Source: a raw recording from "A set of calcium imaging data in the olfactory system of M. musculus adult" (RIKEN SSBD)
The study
In vivo two-photon GCaMP imaging at several levels of the adult mouse olfactory system, from sensory neurons to mitral/tufted cells. The collection compares activity during nasal airflow (natural breathing, artificial sniffing or continuous flow) and during odors at several dilutions.

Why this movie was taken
It is one trial of many, with octylamine 1:100 under periodic airflow, one artificial sniff per 0.6 s; related trials used continuous airflow. Odor, dilution and airflow are inferred from file labels (airflow also from the series' signals). The structures are thought to be mitral/tufted cell dendrites in olfactory bulb glomeruli (inferred); the GCaMP variant is not recorded. Both panels show the same 509 x 24 µm strip, 0.66 µm per pixel. Top: gray fluorescence, fixed contrast, lightly smoothed. Bottom: dF/F against the 47-52 s mean, blurred by 4 µm: black no change, red +30%, yellow +80%, white +150% or more, blue -25%, cyan -50%. 207 frames, 0.106 s apart, each the mean of 3 scans, cover 47.0-68.8 s of a 76 s recording. Stimulus and airflow traces are absent; odor onset near 54 s is inferred from other sampled trials' signal timing. Motion and bleaching are uncorrected, and detector offset is not subtracted. The trial was not chosen for its content and may be uneventful.

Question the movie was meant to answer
Does fluorescence along the strip change during periodic airflow and around odor delivery, and if so where, when and in which direction?

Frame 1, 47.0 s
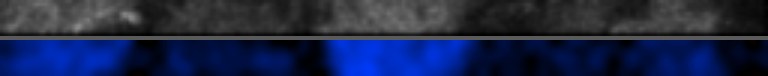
The strip probably crosses several glomeruli of the olfactory bulb, where axons of sensory neurons sharing one odorant receptor excite the apical tufts of mitral and tufted cells. Patches of fine-textured GCaMP fluorescence separated by dimmer gaps fit tufts packed into neighbouring glomeruli: the first three are about 90-95 µm wide, while the two beyond the central one are only about 45 µm, perhaps cut near their edges. A brighter strand at the edge of the first may be a thicker dendrite. Action potentials and synaptic input admit calcium into these dendrites, so GCaMP reports their activity with some lag. In other work, airflow alone drives sensory axons in about half of all glomeruli, with strengths that differ between glomeruli (PMC13116878), and periglomerular and short-axon cells inhibit the projection neurons (PMC6565375). The trial asks how tufts paced by a sniff every 0.6 s change when octylamine, an amine odorant, arrives, perhaps near 54 s.

No odor is expected yet, but the tufts are not all at their average level. The central glomerulus sits about 20% below its 47-52 s mean, the first about 15%, and the others 5-10%, while the gaps stay near zero. Because the dip follows glomerular borders, it probably marks a trough between sniff-driven calcium rises, with the central and first tufts most strongly coupled to airflow. A single frame cannot exclude slower drift or focus movement; rhythmic recovery would support the sniff reading.

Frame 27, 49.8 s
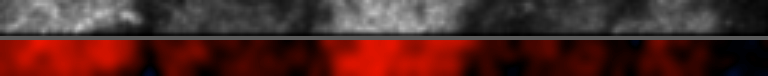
The tufts are being driven by every airflow pulse: calcium in the first and central glomeruli peaks five times between 47.3 and 49.8 s, about every 0.6 s, each time reaching 22-28% above the mean and falling 20-26% below it in between. This steady rhythm supports the sniff reading over slow drift, and defocus is less likely because the gaps barely change and the bright strand stays in place. Each airflow pulse probably makes sensory axons release glutamate, and calcium clears between pulses.

The first glomerulus swings about as strongly as the central one, while the others follow weakly, by about 5-10%. The two strong followers differ slightly in timing. Near 48.4 s, on the rise, the first is still below its mean while the central one has already returned to it; near 49.3 s, on the fall, the central one is already the lower. The central tuft therefore leads by roughly 0.03 s, perhaps through different receptor input or local inhibition.

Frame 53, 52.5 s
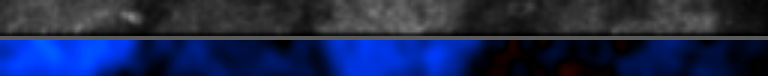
The first and central glomeruli keep cycling with the airflow, once per 0.6 s: both peak about 20-26% above their means at 50.3, 50.9, 51.6 and 52.1 s, with troughs 20-27% below near 50.1, 50.7, 51.2, 51.9 and 52.4-52.5 s. Peaks and troughs hold their size, so sensory drive and calcium clearance appear balanced from sniff to sniff, with no obvious adaptation.

The central tuft's lead recurs in each cycle. At 50.2 s, on the rise, the central tuft is back at its mean while the first is still below it; at 51.1 s, on the fall, the central one is already lower. Earlier arrival of sensory input or quicker inhibition could explain the lead. The other glomeruli follow only weakly, by less than about 15%, perhaps because their receptors respond less to airflow. No added odor response is evident, giving a stable baseline for octylamine.

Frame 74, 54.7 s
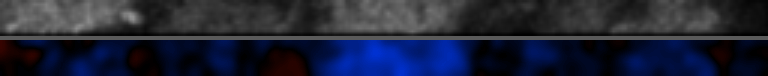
The first and central glomeruli are still driven by the airflow, and octylamine has not visibly added to or suppressed that drive. Calcium in both peaks 20-27% above the mean at 52.7, 53.3, 53.9-54.0 and 54.5 s and sinks about 25% below it between, as in earlier cycles. By 54.7 s the central tuft is already about 15% below its mean, while the first is only slightly below.

On the 0.6 s cycle, this is again the falling phase with the central tuft ahead; at 52.9 s the same order appeared. The lead therefore persists, probably because of input timing or local inhibition. The second glomerulus keeps a faint rhythm, up to about 8-9% above its mean, so weak airflow coupling reaches it too.

If odor arrived near 54 s, sensory transduction and GCaMP could still delay a response, or these receptors may bind octylamine poorly. Only about one sniff has passed, and the onset is inferred, so a later response remains possible.

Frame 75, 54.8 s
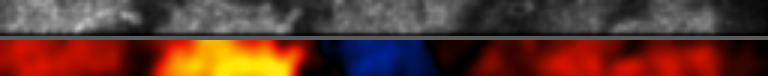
Octylamine has probably reached the sensory neurons, and the tufts now respond glomerulus by glomerulus. Within about 0.1 s, calcium in the second glomerulus climbs from near its mean to about 65% above it, the largest rise so far, and its tuft texture stands out in the raw fluorescence. The first glomerulus and those beyond the central one rise to about 20-25% above the mean. On the airflow rhythm the first should be near its trough, about 20% below, so airflow alone does not explain the jump. The gaps rise far less than the second tuft, so focus movement is unlikely.

The central tuft barely takes part, easing from about 15% to 7% below its mean. Its usual rhythm would have carried it to about 25% below, so it has gained a little calcium, or some light scatters in from bright neighbours; nothing yet suggests odor inhibition. The strongest responder followed airflow only faintly, so airflow coupling does not predict odor sensitivity here. The second glomerulus's receptors may bind octylamine well, or the odor may reach them first, with glutamate from their axons rapidly depolarizing the tuft. This weakens the earlier poor-binding idea for most glomeruli, though persistence is still untested.

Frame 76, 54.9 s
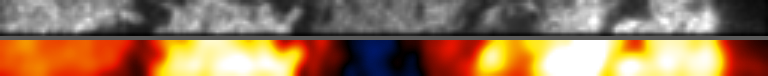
The octylamine response is spreading and growing, with different onset times between glomeruli. The second glomerulus, first to rise, climbs from about 65% to 125% above its mean. The glomeruli beyond the central one jump from about 20-25% to at least 135-150% in about 0.1 s, and their tufts brighten clearly in the raw fluorescence. The first glomerulus gains more slowly, to roughly 45%. The second therefore led without being the strongest. Receptor affinity, odor arrival in the nose or local inhibition could set these latencies, while firing and calcium entry outpace clearance.

The central tuft, strongly driven by airflow, hovers near its mean: its core is about 5% below and its far flank about 25% above. Before odor it would be some 10% below and climbing at this phase, so inhibition is still unproven. The gaps beside it also rise by 25-30%, so part of the flank's gain may be light scattered from bright neighbours.

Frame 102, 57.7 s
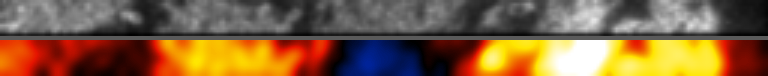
Octylamine now sustains excitation in most tufts, still paced at 0.6 s by the airflow or by the odor pulses it carries. In the second glomerulus calcium swings between about 40-60% and 130-140% above the mean, and in the farthest between about 40-50% and 150%; the one between them stays above 100% even in its troughs. The first cycles from near its mean to about 40-45% above it, but its latest peak reaches only about 33%, so its extra drive may be fading.

The central tuft loses the top of its cycle. Its core now peaks only 0-8% above the mean, against about 25% before odor, while its troughs, about 30% below, are only slightly deeper than before. The airflow-driven rise is therefore curtailed more than calcium is pushed to a new low. Lateral inhibition through short-axon and periglomerular cells is plausible, but octylamine could also reduce the sensory input itself.

Timing shifts too. At 56.7 s the second is already above 110% while the central and farthest tufts have only begun to rise, so its early onset recurs in each pulse. The first now leads the central tuft as well, because its rise has moved about 0.05 s earlier while the central one has not. Odor input probably recruits these axons sooner than airflow alone.

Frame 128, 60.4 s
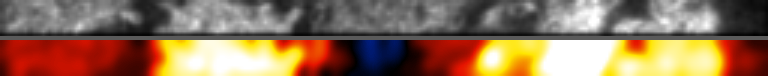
Octylamine still excites the second and far glomeruli after more than 5 s, pulsing with every 0.6 s cycle. At 59.1 s, a trough, calcium falls everywhere, leaving the second tuft about 50% above its mean, the farthest about 35% and the one between near 100%. By 60.4 s the second is back near 130%, within about 5% of its first odor peaks, and the farthest still peaks at 130-140%, so these strong responders adapt only slightly.

The first tuft falls to 10-17% below its mean and peaks about 20-25% above, close to its range before odor. Its odor drive has probably faded or been offset by inhibition.

The central tuft stays curtailed: its core peaks only 2-10% above the mean and sinks to about 30% below, while its far flank may carry neighbours' scattered light. At 58.6 and 60.4 s the first tuft is already 20-25% up while the central core is still just below its mean, so the first keeps its lead on the rise. Earlier odor-driven input to the first explains this more simply than delay of the central tuft.

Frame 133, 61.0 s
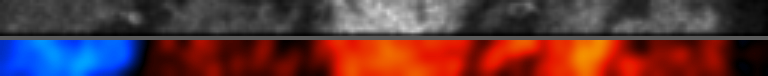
Octylamine drive is probably being withdrawn, and the central tuft escapes its suppression. Calcium in the second glomerulus falls steadily after 60.4 s, fastest around 60.7 s, and the far ones follow from about 60.6 s. By 61.0 s the second sits only about 12% above its mean and the far ones about 15-55%, below their earlier odor troughs. On the 0.6 s cycle they should be climbing strongly again, as they were at 60.3-60.4 s, so the new sniff apparently failed to re-excite them. Odor offset is likely but not recorded.

The central core instead jumps from about 15% below its mean at 60.9 s to about 43% above at 61.0 s, its highest level so far, with its whole texture brightening. Before odor it was only near its mean at this phase. Release from lateral inhibition, or recovery of previously suppressed sensory input, could explain this. The first tuft sinks to about 32% below its mean without any rise, so the two tufts that shared the airflow rhythm now part company. One cycle cannot show whether this persists.

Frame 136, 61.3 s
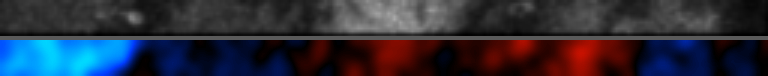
The central tuft fires through one strong airflow cycle, while octylamine-driven excitation drains from its neighbours. Its calcium peaks about 55-60% above the mean at 61.1 s, more than twice its usual pre-odor peak, then falls to only about 10% above by 61.3 s. Its release from suppression therefore looks like a brief rebound, though the next sniff must test this.

The second tuft slides to slightly below its mean and the farthest glomerulus to just under, while the one between stays about 20% up. Their steady fall through a phase that should be a sniff peak strengthens the odor-offset reading, with residual drive or slower clearance in the straggler.

The first tuft instead sinks to just over 40% below its mean, its deepest yet, although before odor it peaked near this phase. It has skipped this sniff. Inhibition recruited by the central burst may deepen this, but the fall began earlier; adapted sensory input is another candidate.

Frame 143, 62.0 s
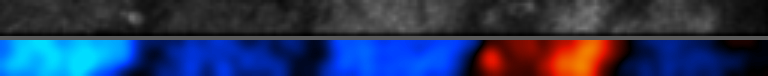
Airflow still drives the central tuft one sniff after its rebound, now back at its pre-odor strength. Its calcium falls to about 15% below the mean by 61.4-61.5 s, returns to about 25% above at 61.7 s, then drops to about 27% below by 62.0 s. The new peak follows the 61.1 s peak by about 0.6 s, so the sniff rhythm holds while the rebound has faded, consistent with a brief release from inhibition or transiently stronger sensory input.

The first tuft reaches about 45% below its mean and recovers only to about 33% below near 61.7 s before sinking again. It has nearly missed a second sniff, so one central burst is unlikely to explain its silence; prolonged inhibition or adapted sensory axons fit better.

The far tuft that lagged in decaying stops falling at about 15% and climbs to about 45% above its mean, slowly while the central one peaks and faster as it falls. Slow clearance alone cannot produce that rise; residual octylamine or other late input probably re-excites it. The second and farthest tufts remain about 10-17% below their means, so this late drive is glomerulus-specific.

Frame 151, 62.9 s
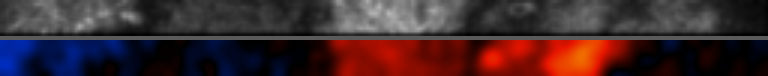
The airflow rhythm is taking hold again: the first tuft rejoins the cycle after nearly missing two sniffs. Its calcium leaps from about 45% below its mean at 62.0 s to roughly the mean at 62.3 s, sinks to about 34% below by 62.7 s and rebounds by 62.9 s. It now swings widely, but its peaks fall short of the pre-odor 20-28%, so some inhibition or sensory adaptation probably lingers. Its rapid return shows that the sensory drive was not lost for long.

The central tuft keeps cycling, with peaks about 17-20% above the mean at 62.3 and 62.9 s, a little below its pre-odor range, and a trough nearly 30% below. By 62.8 s it has begun to rise while the first is still at its trough, so the central lead reappears.

The glomerulus just beyond it stays about 40-50% up, with only a faint ripple that is lowest when its neighbours peak. This sustained excitation, without clear decay, fits residual octylamine bound or cleared slowly near its receptors, or persistent tuft firing. The second and farthest tufts drift back toward their means.

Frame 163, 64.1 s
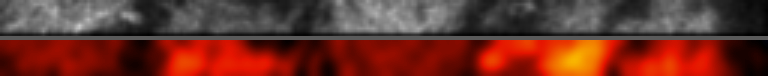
Airflow now drives the second tuft, which barely followed it before odor, to about 13% above its mean at 63.5 s and 27% at 64.1 s, with levels near or below its mean between. Octylamine desorbing from the nasal lining and carried by each sniff could explain this; so could sensitized airflow input or weakened inhibition. The first and central tufts swing from about 28-30% below their means to 7-17% above, so the first has not quite regained its pre-odor peaks.

The farthest tuft has joined the rhythm too, but late: it is still climbing, to about 27%, at 63.6 s after the other three have begun to fall, and stands near 30% and rising at 64.1 s. The straggler beyond the central tuft follows in nearly opposite phase: about 75-85% at 63.7-63.8 s, 50-55% when the first three peak. Late sensory input or inhibition from its neighbours could set this phase. Its persistence and growth argue against simple calcium clearance.

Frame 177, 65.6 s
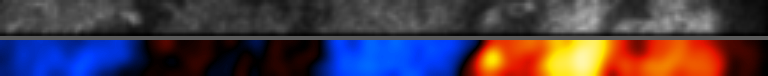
Airflow keeps driving the first, second and central tufts, while the straggler and its farthest neighbour build up a late excitation well after the probable odor offset. The first and central tufts still swing from about 15-20% above their means to 20-27% below. At 64.9 and 65.4 s, both falling phases, the central tuft is lower than the first, so its lead on the fall holds. The second now peaks about 35% up and returns nearly to its mean, stronger than at 64.1 s.

The straggler's peaks climb from about 90% to 110%, while it still dips at its neighbours' 64.7 s peak. A discrete spot beside the central glomerulus follows it, perhaps a dendrite or juxtaglomerular cell sharing its input. This rise requires renewed calcium entry: retained octylamine, persistent tuft firing or waning inhibition could supply it.

The farthest tuft builds to about 60%. It peaks roughly 0.1 s after the first three and well before the straggler, so it keeps a timing of its own.

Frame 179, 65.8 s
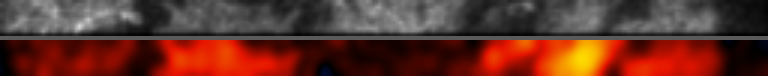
A new airflow pulse drives the first, second and central tufts together, while excitation in the straggler and farthest glomeruli ebbs. By 65.7 s the first has barely moved, from about 20% to 16% below its mean, while the central tuft has already gained about 10%, from 27% to 16% below. By 65.8 s the first is about 14% above and the central one about 6% above. The abrupt step fits a synchronous volley from sensory axons. The second climbs from near its mean to about 30% up, so its post-odor coupling persists. The central tuft still starts first and has covered more of its own swing; it ends lower only because its peaks are now smaller, perhaps through residual inhibition.

The straggler falls from about 110% to 70%, and its neighbouring spot and the farthest tuft decline too, mostly by 65.7 s. Because this fall precedes most of the neighbours' rise, inhibition triggered by their bursts is a weaker explanation for the opposite phase; excitation that lapses before the next pulse fits better.

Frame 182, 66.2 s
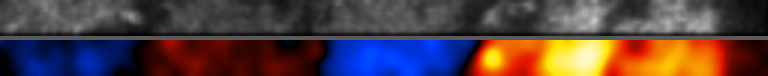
The two groups of tufts trade places within one sniff: the first, second and central tufts peak together at about 65.9 s and then clear calcium, while the straggler and farthest tufts refill. The central tuft gains little, to about 10% above its mean, and is already below it at 66.0 s while the first is still above. It ends about 22-25% down with the first only 10% down, so its lead on the fall persists.

The straggler is lowest at 65.9 s, then climbs from about 60% to 120%, its highest since the probable odor offset and close to its odor-time troughs. The neighbouring spot rises with it, supporting shared input. Such growth requires strong renewed calcium entry; a delayed sensory volley carrying retained octylamine, or tonic firing that resumes once a sniff's inhibition passes, could supply it.

The farthest tuft starts rising by 65.9 s, while the others are still at their peak. Simple release from their inhibition therefore explains its timing poorly, though it could still help the straggler.

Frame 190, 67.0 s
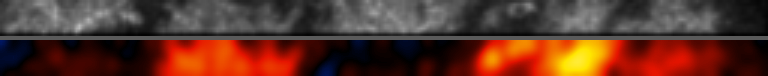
Airflow drives the first, second and central tufts through one full cycle and into the next. All three jump by 66.5 s, fall from 66.7 s and rise again by 67.0 s, with the second and central tufts slightly ahead of the first, so nearly aligned sensory volleys still set the rhythm. The second reaches about 35-37% above its mean, keeping its post-odor coupling. The central tuft gains only about 10% and falls below its mean while the first is still near its own, so its weak peak and early fall recur.

The straggler still works in nearly opposite phase, peaking again near 120%, so its build-up has paused. Each of its large drops, to about 65-75%, begins about 0.1 s before the neighbours' jump and continues through it. Inhibition by their bursts could deepen these drops but would hardly start them. The farthest tuft peaks near 67% at 66.7 s and loses about half of that by 66.9 s, before the next pulse, which fits lapsing late input better than inhibition triggered by that pulse.

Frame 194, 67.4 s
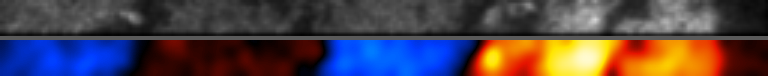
The opposing tufts trade places again: one airflow volley ends in the first, second and central tufts as a later rise builds in the straggler and farthest. The first three peak at 67.1 s, about 20%, 47% and 13% above their means. The central tuft is already slightly below its mean at 67.2 s while the first is still above, so its early fall recurs. The steepest loss follows by 67.3 s, and the central tuft ends about 28-30% down, as deep as recent troughs. Such rapid clearance suggests that firing nearly stops, with local inhibition perhaps helping.

The farthest tuft already rises at 67.1 s, while the others peak, reaches about 67-75% by 67.2-67.3 s and then slips. This repeated order favours its own delayed sensory input over release from their inhibition. The straggler and its neighbouring spot climb only afterwards, the straggler again to about 120%, or 130% at its brightest. Disinhibition could therefore contribute there.

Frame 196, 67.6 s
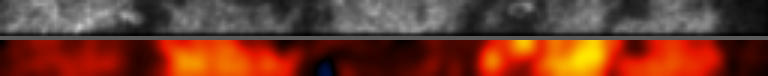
A new airflow pulse re-excites the first, second and central tufts, with the second slightly ahead of the first. By 67.5 s the second has made about 40% of its gain, from near its mean to about 22% up, while the first and central tufts, at about 12% and 17% below their means, have made about 20% and 30% of theirs. Those two jump in the next 0.1 s, to about 18% and 8% above, as the second passes 40%. Sensory input probably reaches the second a few hundredths of a second before the first, or inhibition delays the first.

The farthest tuft loses most of its calcium by 67.5 s, before that jump, again fitting its own input lapsing. The straggler falls steadily from about 120% to 72%, so its neighbours' inhibition remains possible.

A ring-shaped profile, probably a juxtaglomerular cell body with GCaMP excluded from its nucleus, brightens modestly while the adjacent spot dims, suggesting a different input.

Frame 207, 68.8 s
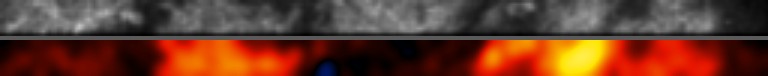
Airflow carries the first, second and central tufts through two more cycles, while the straggler and farthest tufts keep answering late. The first three fall to troughs at 68.1 and 68.6-68.7 s, peak near 68.3 s and are rising again by 68.8 s. By 68.2 s the second and central tufts have each made a slightly larger share of their rise than the first, so both start a little before it.

The farthest tuft reaches about 80% at 67.8 s, its highest since the probable odor offset, then drops to about 50% by 68.1 s while the straggler is still near 125%. At 68.4 s it climbs again, to about 65%, while the first three are high. This earlier timing again favours its own delayed input over simple disinhibition.

Late in the movie the straggler's peaks reach about 140%, nearly 150% in its brightest part, with its neighbouring spot following, before it dips with the last sniff. The central tuft peaks only 11-14% up, about half its pre-odor peak, but sinks to about 27% below its mean, hardly deeper than before odor. Unchanged troughs argue against bleaching as the main cause; lingering inhibition or adaptation is likely. The strip has therefore not returned to its pre-odor state.

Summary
In the olfactory bulb, sensory axons carrying one receptor converge on a glomerulus and excite mitral/tufted dendrites, while local interneurons shape the output. GCaMP reports the resulting calcium, with lag. From 47 to 54.7 s, the first and central glomeruli cycled about ±25% around their means every 0.60 s, the central one leading by about 0.03 s; the others followed by 5-10%. From 54.8 s, probably on octylamine arrival, the second glomerulus rose first, and those beyond the central one passed 130% by 54.9 s. Excitation lasted until about 60.5 s, pulsing at 0.6 s, while the central core's peaks shrank from about 25% to under 10% with troughs only slightly deeper, near -30%. The first glomerulus shifted about 0.05 s earlier in the cycle and lost its extra drive within about 3 s. After probable odor offset, the central tuft rebounded to about +55-60% at 61.1 s, and the first fell to -45% and nearly missed two sniffs before cycling again from 62.3 s. The second then followed airflow more strongly, while the straggler built a late, nearly opposite-phase excitation peaking near 140%.

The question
Fluorescence does change along the strip, so the movie answers the question partly: where and in which direction are clear, but timing relative to the stimulus is inferred. Before odor, the first and central glomeruli rise and fall with each pulse (peaks 47.3-54.5 s); this rhythm is absent before odor in two continuous-flow trials, supporting airflow as its cause. Around odor, the second and far glomeruli rise strongly (54.8-60.5 s), the first moderately and briefly, and the central core loses most of its airflow-driven rise. Those continuous-flow trials also pulse at 0.6 s during odor, so pulsed odor may set that rhythm. Aftereffects persist to 68.8 s. Opposite signs, glomerular borders and negligible drift argue against focus movement. A second periodic trial shows the same pattern, but without stimulus traces or other odors octylamine specificity is unproven, and detector offset leaves amplitudes approximate.

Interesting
1. The straggler builds up again after odor, nearly opposite in phase to its neighbours. The continuous-flow trials show a similar late build-up without a 0.6 s rhythm, so pulsed airflow is not needed for the excitation itself, but appears to shape its timing. Retained octylamine or persistent firing could sustain it; sniff-timed inhibition or delayed input could modulate it. I am confident of the pattern, unsure of the cause. Imaging sensory-axon calcium with nasal flushing and local inhibitory blockade would separate these.

2. The central tuft's airflow response is curtailed during odor, then rebounds at 61.1 s; the repeat trial shows both. Lateral inhibition or reduced sensory input could explain it. Strong lateral inhibition was scarce in other work (PMC6367436), and octylamine weakly excited this tuft under continuous flow, so neither can be assumed. Glutamate imaging of axon output and silencing of short-axon cells could identify the source.

3. The second glomerulus follows airflow by only 5-10% before odor but later reaches 35-49% at peaks, still growing; the repeat trial agrees. Residual odor carried by sniffs, sensitized mechanical drive or weakened inhibition could explain it. I am confident of the change, unsure how long it lasts. Longer recordings, clean-air-only trials and other odors would test these.

